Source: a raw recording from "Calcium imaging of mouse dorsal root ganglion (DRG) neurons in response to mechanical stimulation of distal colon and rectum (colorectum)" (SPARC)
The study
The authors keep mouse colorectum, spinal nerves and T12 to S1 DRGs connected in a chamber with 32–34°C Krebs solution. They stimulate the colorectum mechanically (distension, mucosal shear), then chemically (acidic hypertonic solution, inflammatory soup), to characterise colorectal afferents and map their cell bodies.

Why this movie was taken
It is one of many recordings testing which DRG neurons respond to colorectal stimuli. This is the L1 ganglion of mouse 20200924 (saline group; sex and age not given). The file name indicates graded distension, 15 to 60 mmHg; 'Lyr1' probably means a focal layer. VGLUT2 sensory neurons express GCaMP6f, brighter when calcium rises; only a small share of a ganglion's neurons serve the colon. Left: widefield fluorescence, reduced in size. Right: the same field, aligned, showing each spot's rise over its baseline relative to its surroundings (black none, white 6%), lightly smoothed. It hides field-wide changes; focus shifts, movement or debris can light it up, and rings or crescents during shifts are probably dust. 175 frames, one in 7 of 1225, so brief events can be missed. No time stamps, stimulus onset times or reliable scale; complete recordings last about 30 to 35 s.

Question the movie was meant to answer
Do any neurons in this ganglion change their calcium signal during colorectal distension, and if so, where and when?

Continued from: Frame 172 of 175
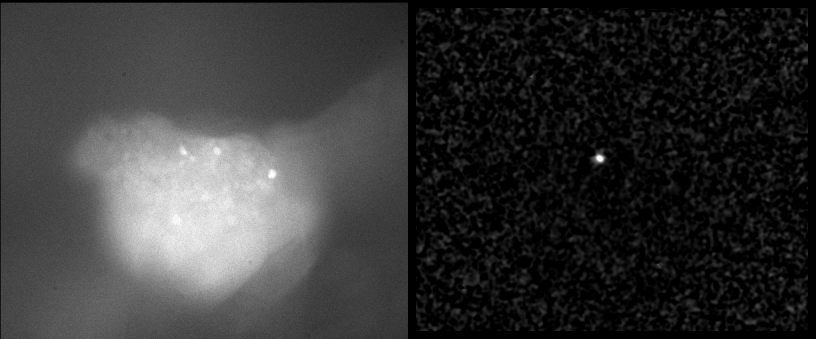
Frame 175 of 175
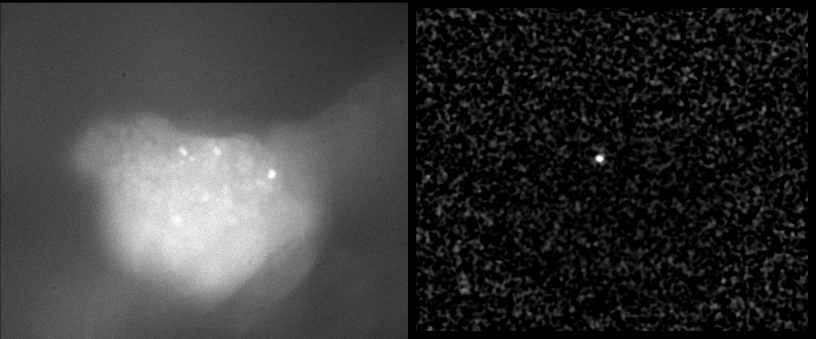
The single responding neuron still holds its calcium high when the recording ends, roughly half a second later if the recording has the usual length. Its fluorescence stays about 7% above its earlier level, below its crest, and no recovery is captured. Continued firing remains the likeliest explanation.

No other soma joins it. The flicker strengthens in the last frame both on and off the ganglion, so it is noise rather than a wave of neuronal activity.

Overall, one focused neuron shows a convincing, sustained rise, late in the movie. It stayed silent through four probable distension steps of increasing pull, then rose more than three seconds after the last release with no visible movement. A high-threshold afferent should have fired during the strongest step, so spontaneous or injury-related activity, or a response to a later gut contraction, fits better than distension itself. Only the pressure trace or a repeat distension could decide.

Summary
The L1 ganglion houses sensory neuron somata. Stretch of the gut wall can make colorectal afferents fire, and spikes invading the soma admit calcium that brightens GCaMP6f. Times assume 30 to 35 s in total.

The neurons began quiet. Three somata near the upper margin were already bright and stayed so apart from a slow fading of two of them, which indicates a standing level rather than a response. The preparation then shifted and was released four times: frames 9 to 32 (from about 2 s to about 6 s), 41 to 64 (7–8 to 11–13 s), 73 to 97 (12–15 to 17–19 s) and 106 to 130 (18–21 to 22–26 s). Each hold lasted roughly four to five seconds, the onsets came 32 to 33 frames apart, and each shift was larger than the last. Dust specks on and off the tissue changed together, so these were movements. Their number, timing and growth fit four increasing distension steps pulling on the nerves. No focused neuron visibly responded during them.

At frame 150 (26–30 s), more than three seconds after the last release, one small neuron beside the leftmost bright soma brightened. Its fluorescence rose about 9% within two to three seconds, eased to about 7% and stayed high to the end, probably through continued firing.

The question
The movie answers most of it. Where and when are clear: one neuron in the upper ganglion, beside the leftmost bright soma, shows a convincing calcium rise. It is absent at frame 134, begins at frame 150, is clear by frame 154 and is sustained through frames 172 and 175, where it is also visible as a separate soma in the fluorescence view. No other soma shows a convincing rise; the specks in frames 48, 76 and 110 are dust displaced by movement.

No focused neuron changed its calcium during the probable distension steps. The one rise came after the last of them, so it is more likely spontaneous than evoked by distension. The pressure trace is missing, so the steps are inferred from movement and from two other distension recordings with the same schedule. Deep or blurred neurons, very brief events, and any rise in the rightmost bright soma, which is partly saturated, could have been missed.

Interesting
First, the neuron responds outside the stimulus. In the L6 recording of this series, neurons brightened with the pulls and were silent after the last release; this cell did the reverse. Ongoing activity is known in a few percent of lumbar DRG neurons in vivo [PMC5898788], so spontaneous firing is a reasonable reading, with injury or a late gut contraction as alternatives. Confidence is moderate; repeated randomised steps with synchronised pressure, then nerve block, would test it.

Second, the ganglion's displacement grows from step to step, from about a third of a small soma's diameter to about one diameter. The gut probably transmits tension along the nerves, which could itself deform axons. The repeated movement is firm and its cause probable. Tracking displacement against pressure, with the nerve slackened or the gut paralysed, would separate distension from contraction.

Third, focal depth matters. Another recording of this same ganglion at a different focus follows the same schedule of shifts, and there a different neuron brightens about a second after the first shift begins and fades over well over ten seconds; that cell shows nothing here. An L1 response to distension may therefore have been out of focus, or may not occur on every trial. Repeating the distension at several focal planes in one session would tell these apart.

